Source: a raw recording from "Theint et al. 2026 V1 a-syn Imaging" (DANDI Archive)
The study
Thy1-jRGECO1a mice received primary visual cortex (V1) injections of alpha-synuclein pre-formed fibrils, which seed aggregates, or a control solution. They were imaged awake through a cranial window over the following months, to ask how cortical alpha-synuclein pathology affects spontaneous and visually evoked activity.

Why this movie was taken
It is one of many recordings in the collection, not chosen for its content. Awake, head-fixed mouse 271 faces a black screen, with no grating stimulus. Two-photon imaging in upper layers of V1; treatment and time after injection are not stated. jRGECO1a brightens in neurons and their processes when they fire; aggregates are not reported. Left: fluorescence, fixed contrast. Right: same field, dF/F above each pixel's 30th percentile in the clip, 0% (black) to 101% (white); faint flickering grain is photon noise. Pixels 1.1 µm. Excerpt of raw frames 1515-2114 of 3000, acquired at 10 Hz, four averaged per frame (0.4 s): 150 frames, 0-59.6 s. Averaging and smoothing hide fast or fine events. Frames are rigidly aligned, but motion in depth remains; bleaching is uncorrected. The view may be rotated or mirrored.

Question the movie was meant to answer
Without a visual stimulus, which cells or processes change in fluorescence, when, how often, and are any changes shared?

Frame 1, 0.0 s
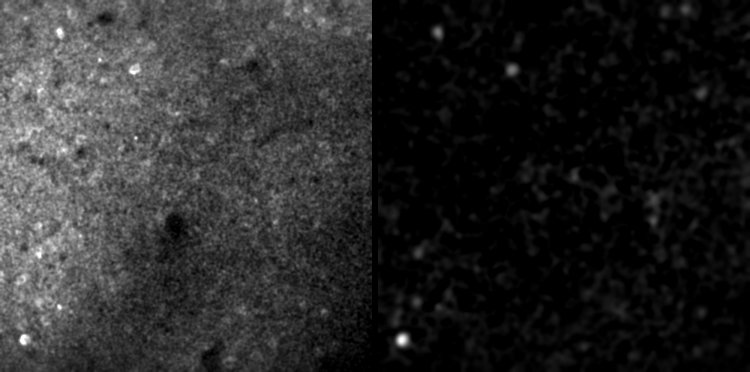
The tissue is upper-layer V1 of an awake mouse, where excitatory neurons, the main cells labelled by Thy1 lines, sit in a dense felt of dendrites and axons. When a neuron fires, calcium enters through voltage-gated channels and binds jRGECO1a, which brightens and then dims as calcium is cleared. In other Thy1-jRGECO1a mice, under light anaesthesia, the half-decay is only about 110–180 ms (PMC6181368), so a short burst should be mostly gone one or two bins later and a signal that stays high implies continued spiking. With only a black screen in view, activity should come mostly from recurrent cortical, thalamic and arousal-related input. The experiment asks whether seeded alpha-synuclein pathology alters that activity, but this mouse's treatment is not given, so nothing here can be assigned to it.

At the start the network is mostly quiet. One compact, soma-sized profile is strongly above its own baseline, two distant ones are moderately raised, and a few others are faintly so. Being active in the same 0.4 s bin does not yet make them coordinated. The surrounding neuropil stays near baseline, arguing against a field-wide event. A few cells look ring-like, as expected when indicator is largely excluded from the nucleus. The unlabelled dark gaps and thin dark branch are probably blood vessels. The smallest bright points may be processes cut in cross-section or lysosomes, where jRGECO1a accumulates in these lines (PMC6181368).

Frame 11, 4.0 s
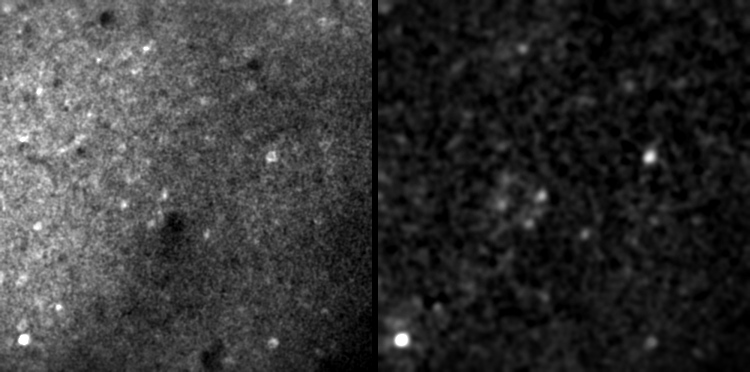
The local network passes from a lull into a patchy bout of activity. The strongly active neuron from the opening dims within 0.8 s and is near baseline by 1.2 s, when almost the whole field is quiet; another cell flashes briefly at 0.4 s. The opening neuron brightens again from 2.0 s and stays about as bright as at the opening from 2.4 to 4.0 s. With an indicator this fast, such a plateau means that it keeps spiking or fires repeated bursts.

Other neurons join at different times: one distant cell flashes at 2.0 s, a few scattered cells brighten at 2.8 s, and another builds from 2.8 s to a strong peak at 4.0 s, when a loose cluster beside the dark, probably vascular gap also brightens. This staggered recruitment argues against one synchronous volley.

The neuropil climbs with them, from about 8% below its usual level at 1.6 s to about 8% above it at 4.0 s. Growing synaptic or arousal-related drive to many axons and dendrites would do this. Single rings fade in and out of the photon noise, but the vessel shadows hold their place and contrast, so a new depth is not needed to explain the new cells.

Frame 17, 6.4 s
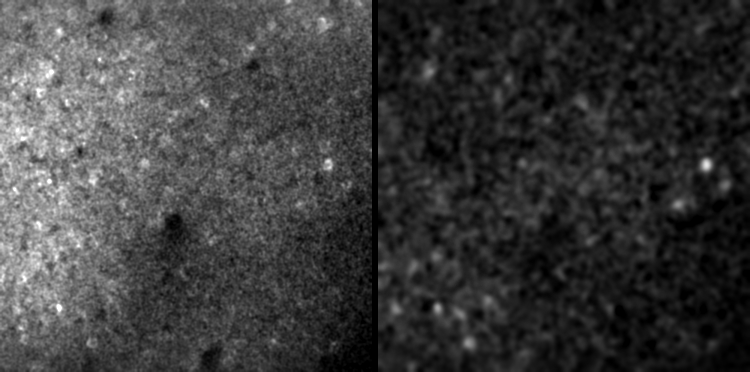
The 4.0 s bout breaks up, and drive then returns abruptly at 6.4 s. Its strongest contributors fade quickly, and different soma-sized profiles take their place. The neuron bright from the opening stays high at 4.4 s but has dropped sharply by 4.8 s, while the distant cell that peaked at 4.0 s is already dim at 4.4 s. Beside the probable vessel, one cell peaks at 4.4 s and is nearly gone one bin later. At 4.8 s few somata are raised; a scattered set rises modestly at 5.2 s and is partly replaced at 5.6 s. Losses within one or two bins fit short bursts seen through a fast indicator, so the turnover looks like sparse, asynchronous firing.

At 6.4 s a soma flashes to about twice its baseline, next to two fainter ones, one of them already raised at 6.0 s, so the three did not start together. In the same bin the neuropil jumps across the whole field from about 2% to 14% above its usual level, the highest so far. A step that broad and fast points to shared synaptic or arousal-related input reaching many dendrites and axons, even though few cell bodies have followed yet.

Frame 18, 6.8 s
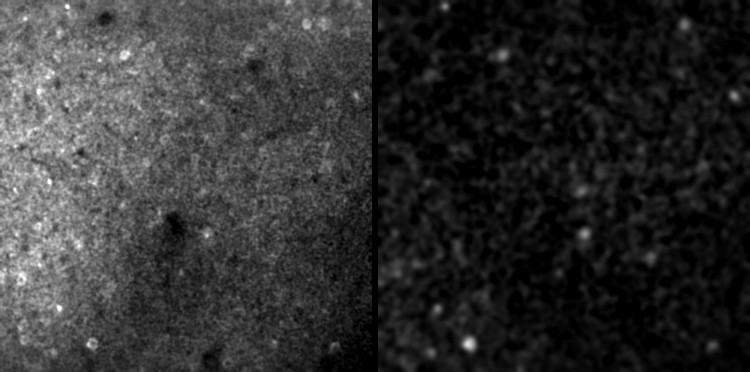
The drive that arrived at 6.4 s eases for one bin, and the few cells that fired with it fall quiet. The neuron that led the 6.4 s group drops from about a doubling of its baseline to roughly a quarter of that rise, and its fainter neighbours also fade. With half-decays of 110–180 ms in Thy1 lines (PMC6181368), this is what should remain 0.4 s after a short burst, so no movement is needed to explain it.

The neuropil dims with them, from about 14% to 6% above its usual level, across the whole field. Input to the axons and dendrites has probably paused rather than ended. The darker background also makes resting rings and thin vessel branches easier to see.

Recruitment of cell bodies remains individual. One soma in the weak group noted at 6.4 s becomes the strongest in the field while its neighbour dims, and a cell near the field edge roughly doubles its rise from the bin before. Other raised somata, including one beside the large probable vessel, are scattered, with no coordinated somatic event yet.

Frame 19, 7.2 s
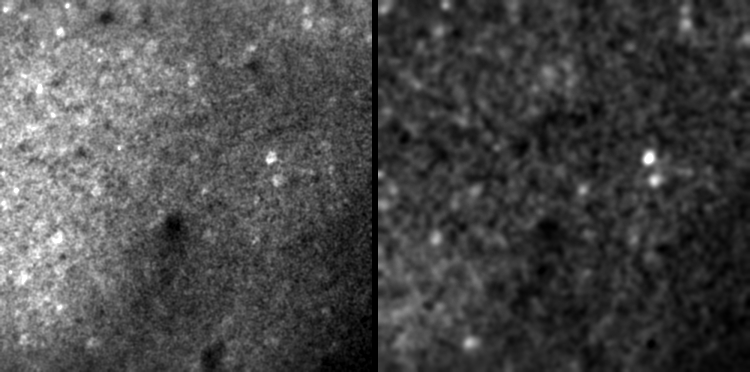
A strong wave of input now reaches the whole local network: the neuropil jumps from about 6% to 21% above its usual level in one bin, the highest so far, and rises throughout the field, most in the lower dense region. Many axons and dendrites must be admitting calcium together, as broad synaptic or arousal-related drive would cause. In other awake V1 recordings, neuropil fluctuations are coherent over at least 200 µm (PMC5519560). Vessel lumens brighten far less than the neuropil, as out-of-focus light would make them, which argues against stray light. Fine structure is a little less crisp, so a slight movement may accompany the surge, but the vessels stay in place.

Cell bodies are only beginning to follow. Two neighbouring somata more than double their baseline. The upper one is the same neuron that built to a peak at 4.0 s, now firing again. Several dense-region somata are starting to rise. The soma strongest at 6.8 s dims only partly, so it is probably still spiking, while the cell beside the vessel returns to near baseline. The broad input therefore reaches the neuropil before most somata show a large response.

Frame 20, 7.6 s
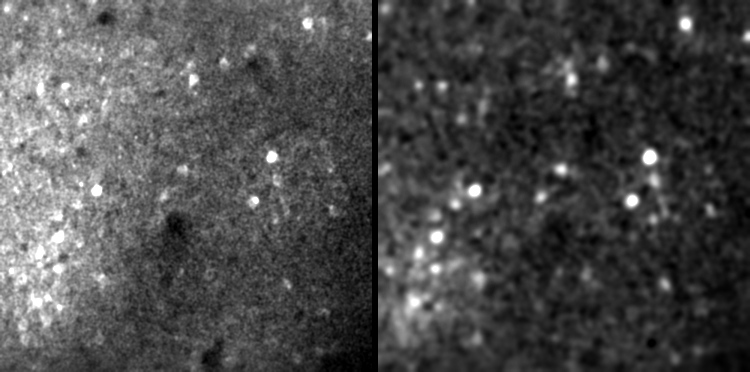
The network discharges: many neurons across the whole field brighten within one 0.4 s bin, the most widespread somatic co-activation so far. About 36 compact profiles now stand clearly above their surroundings, against about 15 one bin earlier and ten or fewer in the opening seconds. Several exceed a doubling of baseline, including cells in the dense region, the upper of the two neighbours from 7.2 s, and distant cells toward the field edge.

This is far more overlap than independent timing would give, so the cells probably share an input. The neuropil supports that. It surged one bin earlier and is still about 20% above its usual level, easing slightly in the upper field but rising further in the lower dense region where most somata light up. Broad synaptic or arousal-related drive, amplified by recurrent excitation, would recruit neuropil first and then somata in this order. Dark vessels stay in place and just as dark, so a new focal plane is a poor explanation.

Recruitment is still selective. Many cells show no large rise of their own, the lower neighbour stays high without rising further, and the cell strongest at 6.8 s keeps fading.

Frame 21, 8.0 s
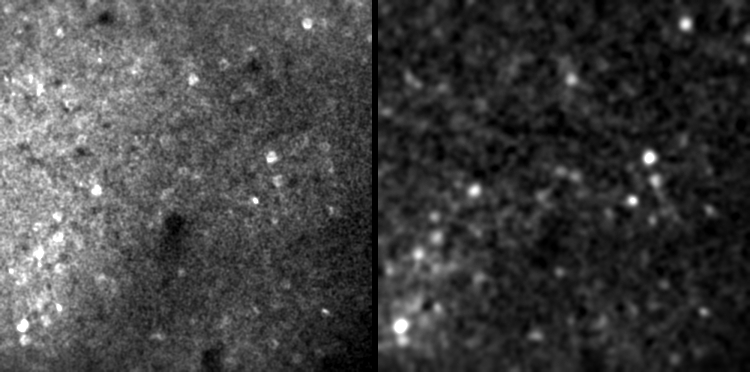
The shared discharge starts to subside, but many of its neurons are still firing. Several of the brightest somata, including widely separated cells outside the dense region, dim only partly over 0.4 s and stay in place. The brightest keeps more than four-fifths of its rise. An indicator that halves in 110–180 ms (PMC6181368) would lose most of its signal in that time, so these cells probably went on spiking after 7.6 s. Others, including two strong dense-region somata, drop by about half or more, as expected if their bursts ended sooner.

The neuropil falls too, from about 20% to 15% above its usual level, so the broad drive is waning along with the somata.

Recruitment is not finished at the edge of the dense region. A soma that was not distinct at 7.6 s is now the strongest there, and the faint neighbour just below it lies where the neuron bright at the opening was. That neuron is therefore probably firing again, slightly after most of the others. Shared drive is reaching the cells with different delays, or passing between them.

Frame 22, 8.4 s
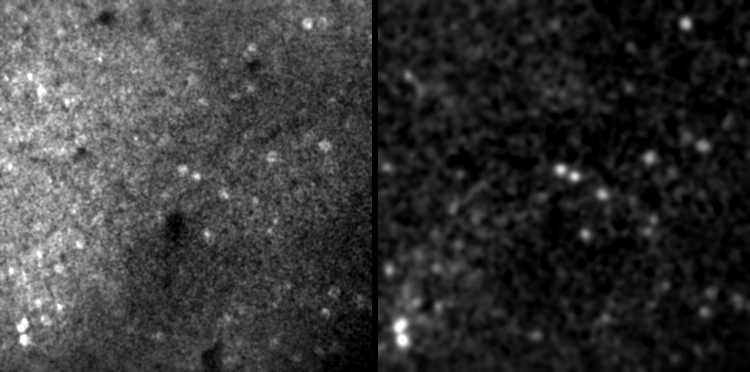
The first wave of shared activity has nearly drained away, leaving a smaller set of late-firing neurons. The neuropil falls to about 8% above its usual level, from 21% at 7.2 s, and most somata of the 7.6 s group dim in their own positions. The field-edge soma and the brightest soma beyond the large probable vessel stay clearly raised, while the strong one just outside the dense region has lost much of its signal. These unequal losses fit bursts that ended at different times, and the fast clearance of jRGECO1a in Thy1 lines allows a large drop in one bin.

Near the probable vessel, two adjacent somata become bright together and two more rise nearby. One of the pair also fired at 7.6 s and has brightened again, so this is partly a second burst rather than an entirely new group. Local connections or shared input could link them.

At the edge of the dense region the opening neuron rises to match the strong soma beside it. Both brighten or hold while the neuropil dims, so their signal is not background; they are probably still spiking.

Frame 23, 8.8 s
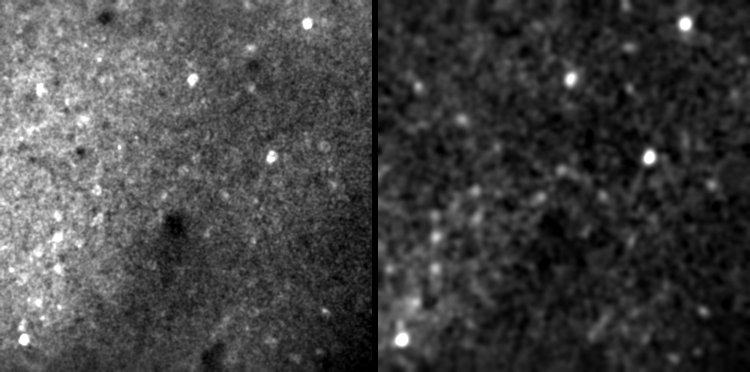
A second wave of shared activity sweeps the network. The neuropil rises again across the whole field, from about 8% to 17% above its usual level, and the number of bright somata climbs with it. Three widely separated neurons brighten strongly in this bin: the field-edge cell, one in the upper field, and the brightest cell beyond the large probable vessel. All three also fired at 7.6 s and reappear within about a pixel of the same places, so the same neurons have been recruited twice, 1.2 s apart. A returning broad input, or reverberation among connected cells, could do this.

Several dense-region somata that fired at 7.6 s also brighten again. The two adjacent somata near the probable vessel fade, the stronger by more than half, as a short burst seen through this fast indicator should. In the pair at the edge of the dense region, the opening neuron stays very bright while its neighbour weakens, so neighbours under the same drive still end their bursts separately.

Thin processes come and go at the level of photon noise. Vessels remain in place, so the changes are better read as firing than as a new plane.

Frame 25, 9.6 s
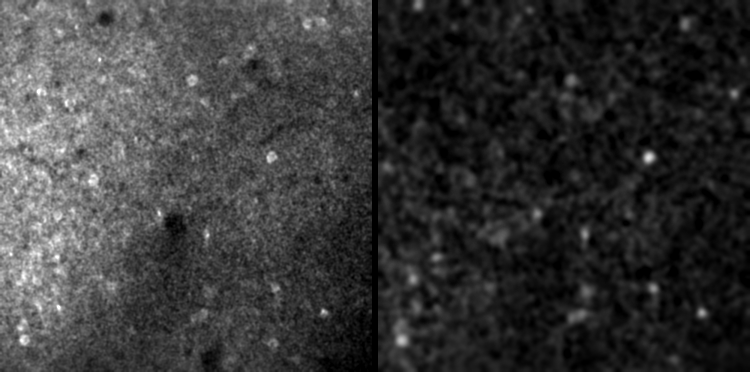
The second wave holds through 9.2 s and then subsides. The neuropil stays about 17% above its usual level at 9.2 s and falls to about 10% by 9.6 s, and the number of bright somata drops with it. The three widely separated neurons of 8.8 s remain strong at 9.2 s, then dim in place to ring-like profiles. Because jRGECO1a in Thy1 lines halves in under 0.2 s, their brightness at 9.2 s means that they were still spiking. Their losses differ: the one beyond the large vessel stays clearly raised, so it probably fires longest.

In the dense region, four compact profiles in a row are bright together at 9.2 s and mostly lost by 9.6 s. All four lie where profiles rose at 7.6 s, at least three of them strongly, so the same local set has joined both waves. They could be neighbouring somata or parts of one process. Shared input or local recurrent excitation could bring them up together. The rapid fall fits the end of their bursts as the neuropil drive drops, with no need for a depth shift.

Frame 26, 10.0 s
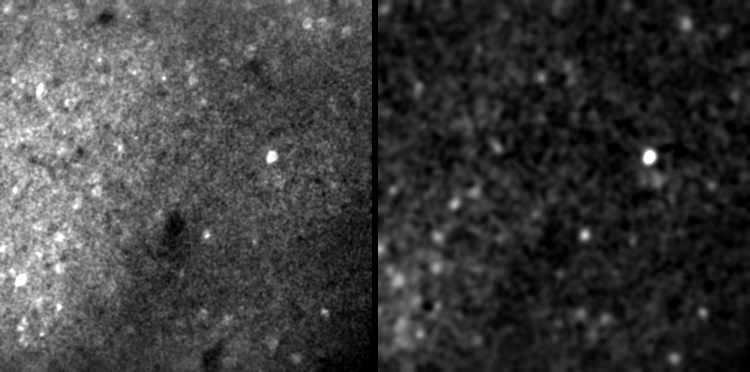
A third, weaker wave follows. The neuropil edges up to about 12% above its usual level, mainly in the dense region, where several somata rise again in places that were bright at 7.6 s. Each wave so far has come 1.2–1.6 s after the last and has recruited fewer cells, as if a broad drive were returning with less strength or the network were reverberating as it runs down.

The neuron beyond the large vessel, which stayed clearly raised at 9.6 s, fires strongly once more. Its soma goes from a dimming ring to a filled, saturated profile in the same place. The field-edge neuron recovers only slightly and the upper one not at all, so this wave has lost two of the three widely separated cells. Their earlier co-activation was therefore a recruitment by shared events rather than fixed coupling.

One very bright dense-region soma has risen about 70% above its own baseline, so much of its brightness is a real response on top of high resting fluorescence. The large probable vessel keeps its place and its darkness, so these cells have not simply come into focus.

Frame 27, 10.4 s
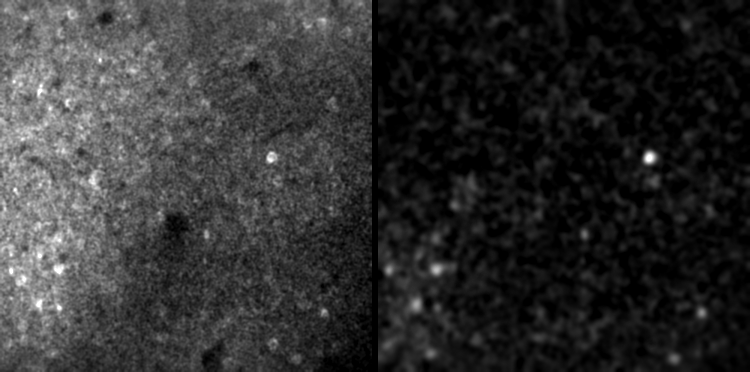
The run of shared activity is ending, and a few neurons outlast it. The neuron that fired again at 10.0 s keeps a high calcium signal: its soma dims only partly and stays in place. As jRGECO1a in Thy1 lines halves in under 0.2 s, it has probably kept spiking into this bin, which supports a real renewed burst at 10.0 s.

The neuropil dims across the whole field, from about 12% to 5% above its usual level, so the broad drive is falling away. The rings and thin vessel branches stand out better mainly because the tissue around them has darkened. The compact cell beside the large vessel falls to a faint signal.

In the dense region, three somata that were already raised at 10.0 s hold or increase their signal against this dimming, while the very bright soma among them drops close to baseline. All three lie where somata were bright at 7.6 s, so they are the tail of the third wave, probably firing slightly longer than their neighbours. No field-wide recruitment accompanies them.

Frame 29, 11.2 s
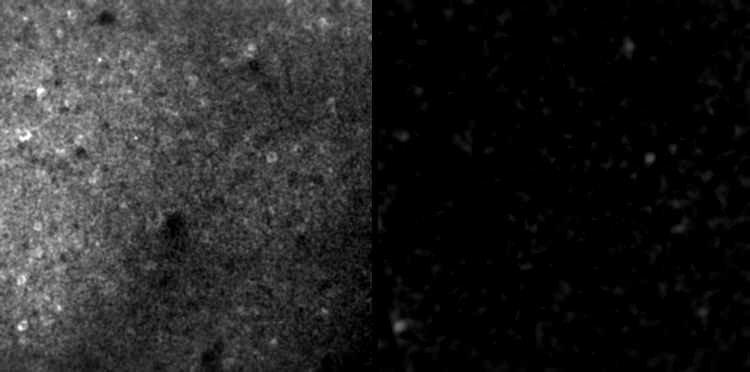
The run of population waves is over and the network settles into a lull. The neuron that outlasted them, beyond the large vessel, stays a ring in the same place while its signal falls in steps, clearly raised at 10.8 s and weak but visible at 11.2 s. A decline this slow is longer than one jRGECO1a transient in a Thy1 line, so its spiking probably tapered off rather than stopping at once.

The three dense-region somata bright at 10.4 s are nearly gone by 10.8 s, as expected when short bursts end and calcium is cleared within a bin. At that region's lower edge a soma appears strongly at 10.8 s, then dims partly in place. It lies where a strong soma fired at 8.0 and 8.4 s, so it has probably fired again after the rest of the network.

By 11.2 s the neuropil has dropped from 5% above to about 4% below its usual level across the field. Synaptic drive has probably fallen to below average after the shared event, through withdrawn input, recruited inhibition or fatigue of the cells and synapses. Only a few isolated cells stay raised, with no shared event.

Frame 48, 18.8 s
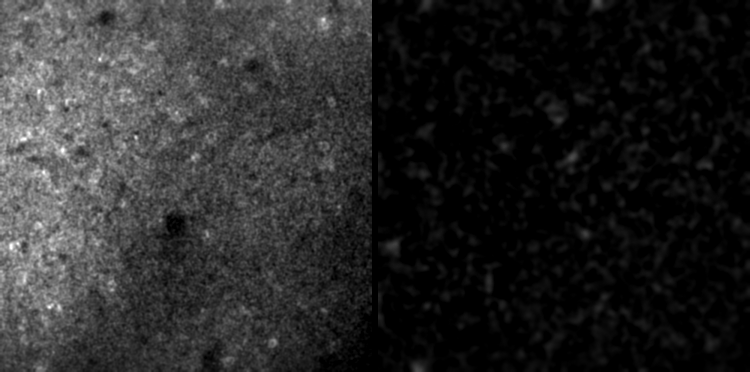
After the shared waves the network stays sparsely active, with isolated neurons taking turns and no widespread somatic recruitment. A dense-region cell is bright at 12.4 s, absent at 13.6 s and weakly raised in the same place at 15.2 s, so it probably fired twice.

At 13.6 s a neuron above the large probable vessel roughly doubles its baseline. It remains raised in place at 15.2 s, far longer than one transient should last, so it probably keeps firing at a low rate. One bin later, at 14.0 s, two other separated cells flash strongly: one near the field edge beyond the vessel and one at the outer edge of the dense region. At 16.0 s four more scattered cells peak together, and they have mostly faded by 16.8 s, as brief bursts should.

The neuropil climbs from about 6% below its usual level at 12.0 s to about 4% above at 13.2–13.6 s, and returns to just below it by 17.6 s. This slow swell spans the time when most of these cells fire. Mild synaptic or arousal-related input may therefore be raising the odds of firing without driving the cells in unison. By 18.8 s only weak scattered signals remain.

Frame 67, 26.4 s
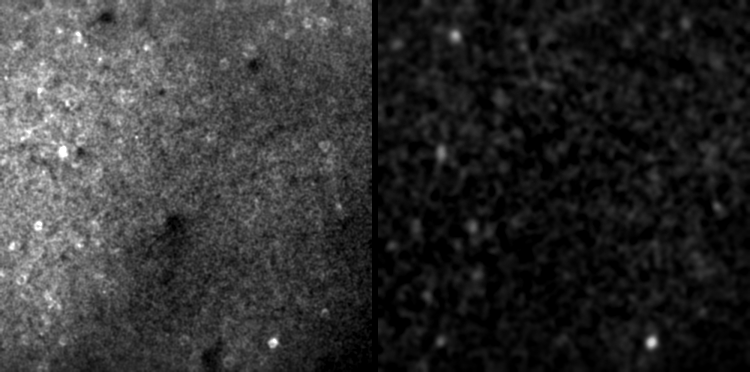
The network stays sparse, with neurons mostly brightening in turn. The best evidence for firing is a soma in the dim tissue well beyond the large probable vessel. It is already a ring in place at 18.8 s, brightens weakly at 20.0 s, more clearly at 22.4–22.8 s, and becomes a filled, strongly raised profile at 26.4 s, which probably reflects strong spiking after smaller bursts.

Other cells have their own timing. At 19.2 s two touching somata low in the dense region rise together as a third cell flashes at the bottom edge. At 22.4 s the cell near the field edge that fired at 14.0 s fires again. Another soma, above and to one side of the large vessel, brightens at 24.0 s and stays weakly raised until 25.2 s. That is too long for one short burst, so it probably keeps firing at a low rate.

An upper dense-region soma and a weaker field-edge profile are both raised at 21.2 and 26.4 s, but the first leads and has faded while the second is still rising at 26.8 s. Their overlaps are loose. The neuropil is only slightly above its 18.8 s level, without field-wide somatic recruitment.

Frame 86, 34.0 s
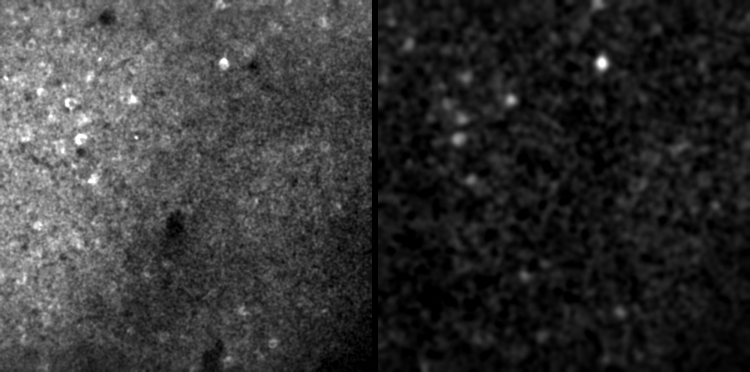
The network forms two small active groups, with scattered, sequential firing between them. The neuron beyond the large vessel that was strong at 26.4 s peaks at 26.8 s, dips, and is moderately raised at 27.6 s and near baseline at 28.8 s. It then fires strongly again at 29.6 s, so it works in repeated bursts.

From 27.6 to 28.4 s about ten cells overlap. A very strong soma at the dense region's lower edge fades in place from 27.6 to 28.8 s, and another beyond the vessel fades with it but more slowly. A cell at the outer edge of the dense region starts at 28.0 s and one near the vessel peaks at 28.4 s. Graded losses and staggered onsets fit individual bursts, not a change of plane.

One dense-region soma is raised from 30.0 to 31.2 s, weak around 32.0 s and bright again from 32.8 to 33.6 s, two sustained bouts of firing.

At 34.0 s several neighbouring dense-region somata and a distant one beside the upper dark gap are raised together. The distant cell and part of the group build from 33.2–33.6 s, while the neuropil rises from about 1% below to 8% above its usual level. Shared drive is the simplest cause.

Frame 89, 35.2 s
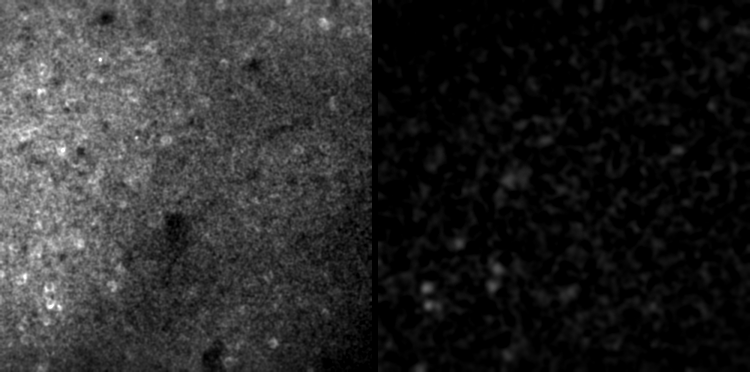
The small active group seen at 34.0 s stops firing, and the local network enters another lull. The neuron beside the upper dark gap falls from the strongest signal in the field to about a quarter of that rise by 34.4 s and stays a faint ring in place through 35.2 s. With jRGECO1a halving in 110–180 ms in Thy1 lines (PMC6181368), that is an ordinary clearance once spiking stops. The dense-region group also fades in steps: one member is still clearly raised at 34.4 s and the others are weak remnants, all low by 35.2 s. Cells that built up together and then cleared together make shared drive more credible.

The neuropil follows more slowly, from about 8% above its usual level at 34.0 s to near it at 35.2 s, as a broad input that outlasts the somatic bursts would produce. Vessels keep their contrast, so tissue movement is not needed.

By 35.2 s, two neighbouring rings low in the dense region and a nearby pair are modestly raised. Weak local firing could explain them; no widespread recruitment follows.

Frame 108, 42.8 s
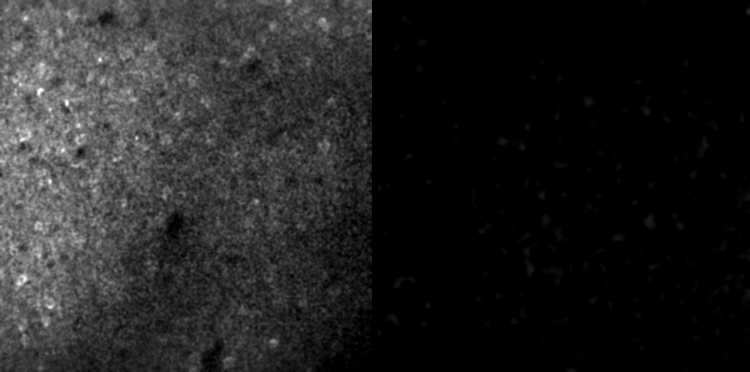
The network keeps firing sparsely and sequentially, then drops into the deepest lull since the one near the start of the clip. One dense-region soma fires in a train of bursts: it is raised at 35.6 s, again at 36.4 s and again at 37.6 s, with dips between, and is lost by 39.2 s. One of the two low rings noted at 35.2 s becomes bright at 38.8 s and holds until 39.6 s, about 1 s of firing. It is still a ring in place at 40.4 s with its signal mostly gone, as calcium clearance predicts.

Isolated strong flashes follow elsewhere. A mid-field cell more than doubles its baseline at 39.6 s. At 42.0 s a soma near the field edge does the same while several weaker profiles rise, and most are nearly gone one bin later.

The neuropil is slightly raised at 36.4 s, low at 40.4 s, higher at 41.6 s and about 8% below its usual level at 42.8 s. These reversals rule out bleaching as the main cause. Resting rings and vessels are, if anything, slightly crisper at 42.8 s, so falling synaptic or arousal-related drive is the likelier reason, and somatic firing stops with it.

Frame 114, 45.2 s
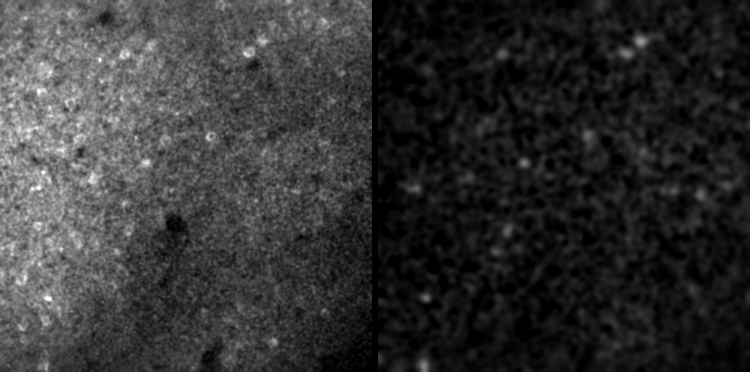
The network climbs out of the 42.8 s lull through a gradual neuropil rise, while individual neurons still brighten mostly in turn. The neuropil goes from about 8% below to 8% above its usual level over 2.4 s and across nearly the whole field. Fine structure stays equally sharp throughout, so returning synaptic or arousal-related drive is the best explanation, and the number of active somata grows with it.

The neuron beyond the lowest dark, probably vascular gap, the one that fired at 26.4 and 29.6 s, flashes at 44.4 s and remains in place at 44.8 s with its signal almost gone. A short burst clears that quickly in a Thy1 line. A mid-field neuron, the cell that flashed at 39.6 s, peaks at 44.8 s and is a weaker ring in place at 45.2 s, also fitting calcium clearance.

Two adjacent somata near an upper dark gap are raised together at 45.2 s, but one was already rising at 44.8 s while the other had not begun. Shared local input could still link them, with different delays. Other scattered cells are moderately raised in the same bin, without a volley like the one at 7.6 s.

